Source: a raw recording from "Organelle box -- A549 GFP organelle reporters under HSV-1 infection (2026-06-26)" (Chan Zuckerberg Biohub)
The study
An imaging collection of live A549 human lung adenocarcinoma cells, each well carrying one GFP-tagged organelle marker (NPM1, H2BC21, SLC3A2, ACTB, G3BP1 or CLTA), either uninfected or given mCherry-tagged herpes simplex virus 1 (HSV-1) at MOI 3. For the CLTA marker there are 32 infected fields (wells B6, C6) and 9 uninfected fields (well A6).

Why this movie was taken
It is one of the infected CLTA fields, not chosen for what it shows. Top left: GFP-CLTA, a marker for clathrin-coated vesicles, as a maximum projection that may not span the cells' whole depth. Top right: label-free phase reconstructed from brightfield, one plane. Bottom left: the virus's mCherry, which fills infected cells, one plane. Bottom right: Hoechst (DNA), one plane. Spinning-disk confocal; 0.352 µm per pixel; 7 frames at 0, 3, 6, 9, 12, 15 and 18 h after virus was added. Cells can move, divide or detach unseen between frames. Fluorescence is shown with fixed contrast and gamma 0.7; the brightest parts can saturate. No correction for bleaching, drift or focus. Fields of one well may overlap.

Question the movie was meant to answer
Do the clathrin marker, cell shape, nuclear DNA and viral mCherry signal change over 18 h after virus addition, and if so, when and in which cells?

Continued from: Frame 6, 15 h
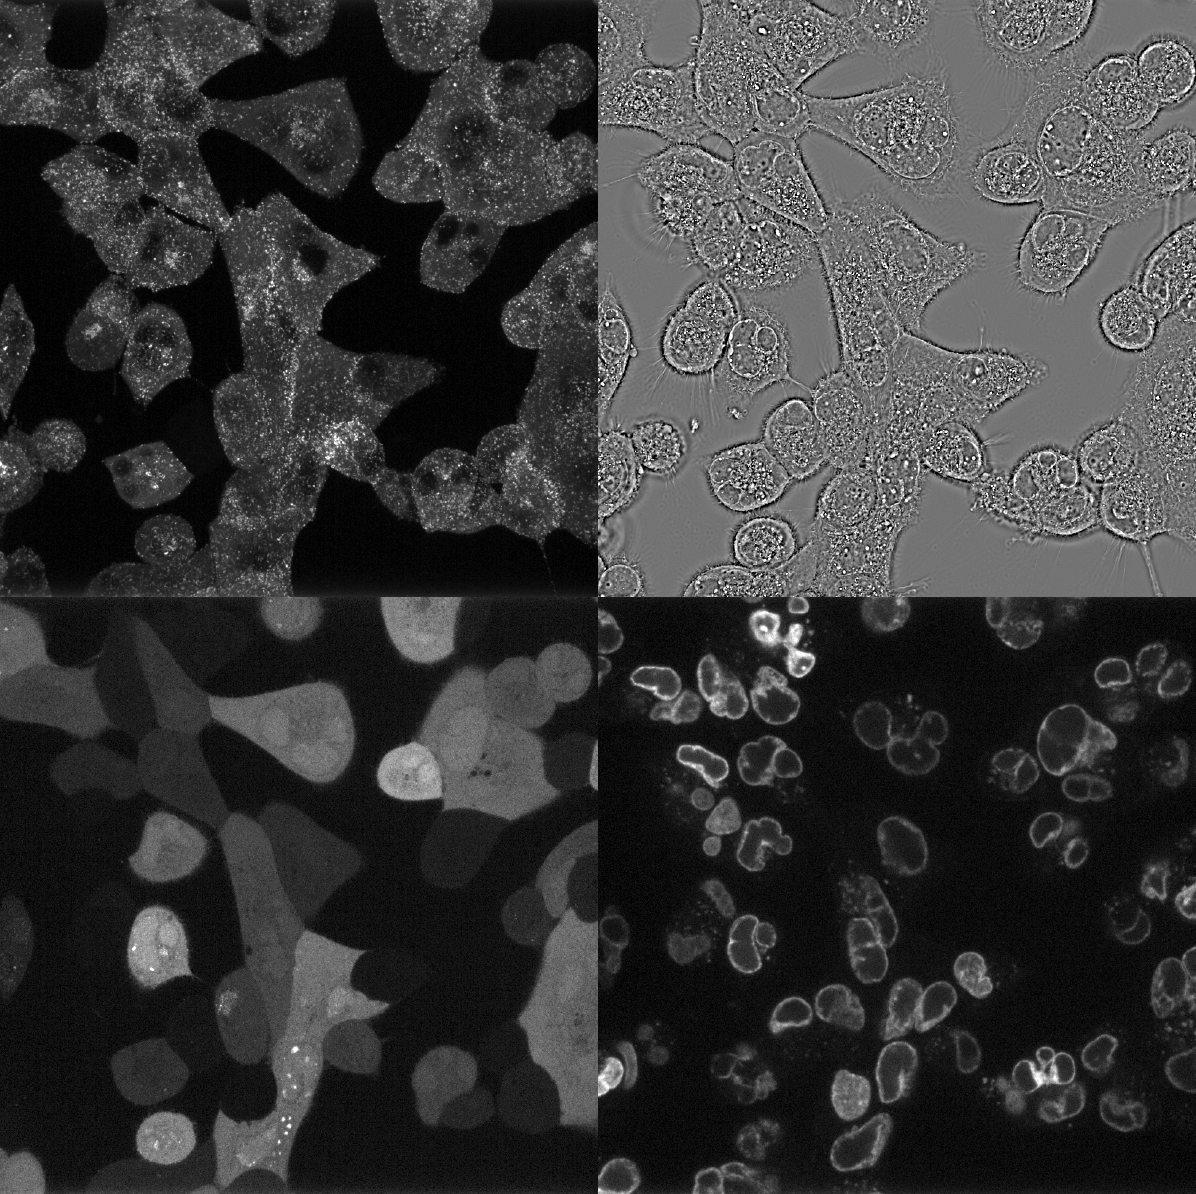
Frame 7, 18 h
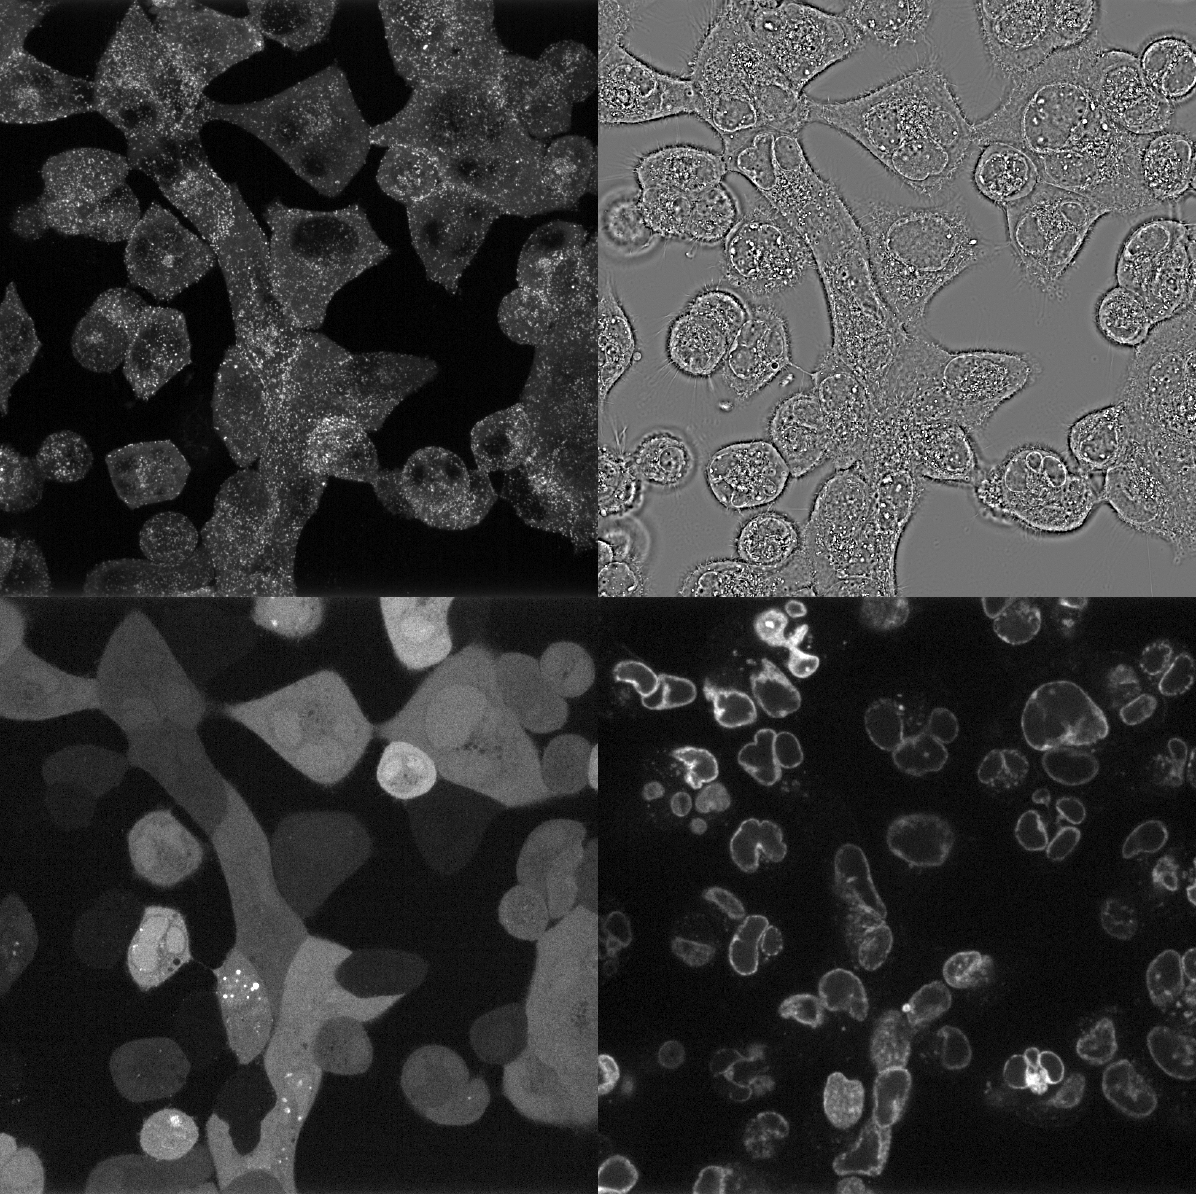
Infected cells are converging in viral expression: early mCherry-positive cells, including the likely syncytium and the small bright cell, have levelled off, while late starters keep rising. A small round cell near the large positive cell at right has brightened about threefold. The syncytium's other neighbour has more than doubled, and its few faint mCherry spots are now large and bright, fitting viral protein gathering in assembly sites, aggregates or lysosomes.

A second fusion has probably occurred, in the upper-left group. At 15 h a dim cell met one with over twice its mCherry at a sharp border. That border is gone in mCherry and no longer clear in phase, and one even mCherry level now surrounds two nuclei. Mixing of the two cytoplasms explains this best, although a coincidental catch-up by the dim cell is possible.

mCherry alone is a poor readout of progress: a weakly positive, spread cell beside the syncytium has an enlarged, dark-centred nucleus with rimmed Hoechst, as expected if replication compartments were filling it.

Contraction is no longer general. The fan-shaped cell now meets the large positive cell through a narrow bridge, but their similar mCherry cannot distinguish contact from fusion. Near the left edge, a rounded, defocused cell is probably lifting off. CLTA puncta persist throughout, so 18 h of infection has redistributed clathrin structures in some cells without visibly eliminating them.

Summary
HSV-1 enters these A549 cells, expresses its genes and is known to copy its DNA in the nucleus, pushing host chromatin outward (PMC6832731). Clathrin meanwhile coats vesicles at the plasma membrane and the trans-Golgi and endosomes. At 0 h the cells form a nearly continuous sheet, with CLTA puncta and bright juxtanuclear clusters. Cells begin separating slightly by 3 h. By 6 h several have contracted or rounded, a few nuclei have dim interiors with rimmed Hoechst, and three of these cells carry barely detectable mCherry. mCherry covers about a third of the cell area at 9 h, climbs steeply by 12 h and reaches most remaining cells by 15 h. Early positives level off by 18 h while late starters keep rising. Margination spreads from 6 to 15 h. One probable syncytium, visible from 9 h, keeps several nuclei in a row, and a second probable fusion appears by 18 h. Contraction eases after 12 h, and some cells re-extend processes. CLTA puncta persist, although some juxtanuclear clusters scatter into coarse puncta.

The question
Largely answered, except for clathrin. Viral mCherry changes clearly but asynchronously: barely above background in three cells at 6 h, faint in a subset at 9 h, widespread at 15 h. Nuclear DNA also changes clearly, with rims in a few nuclei at 6 h and in over half by 15–18 h; in three uninfected fields rims stayed at 7% of nuclei or fewer and mCherry never appeared. Cell shape changes most between 6 and 9 h, when bare area rises from 7% to 29%. Two other infected fields opened on the same schedule, while the uninfected ones, which began sparser, filled in and showed mitotic figures to 18 h, so infection is the likely cause. Handling differences between wells are not described. Clathrin is the weakest answer. Bright clusters occupy less of the cell area by 18 h, but two of three uninfected fields lost a similar share, and rounding and the projection confound this; puncta remain at 18 h. Per-cell tracking in three dimensions is needed.

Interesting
1. Margination and mCherry are poorly coupled. A spread cell beside the syncytium has a dark-centred nucleus at 9 h with mCherry near background. By 18 h that nucleus has enlarged, yet the cell remains several times dimmer than the syncytium. Viral DNA replication may outrun reporter accumulation, or the reporter may be weak there. I am fairly sure of the mismatch, not the cause. Staining for ICP4 and ICP8 would test it.

2. Fusion is selective. One cell, faintly positive with a marginated nucleus at 6 h, lies where the syncytium appears at 9 h; the other enclosed nuclei marginate only by 12 h, as if fusion shared one cell's mCherry ahead of their own nuclear change. Yet at 15 and 18 h a cell almost enclosed by the syncytium stays near mCherry background, with evenly textured Hoechst, and seems not to have fused. It may have escaped infection, suppressed it or started late. Confidence is moderate because cells overlap. Longer imaging, viral genome FISH and a membrane dye could decide.

3. In several lobed or split nuclei, multiple lobes marginate together (9–18 h). Viral compartments may form in each lobe, through connections or separate genomes. I am confident of the rims and unsure of the mechanism. Three-dimensional imaging with ICP8 and lamin labels would show which.

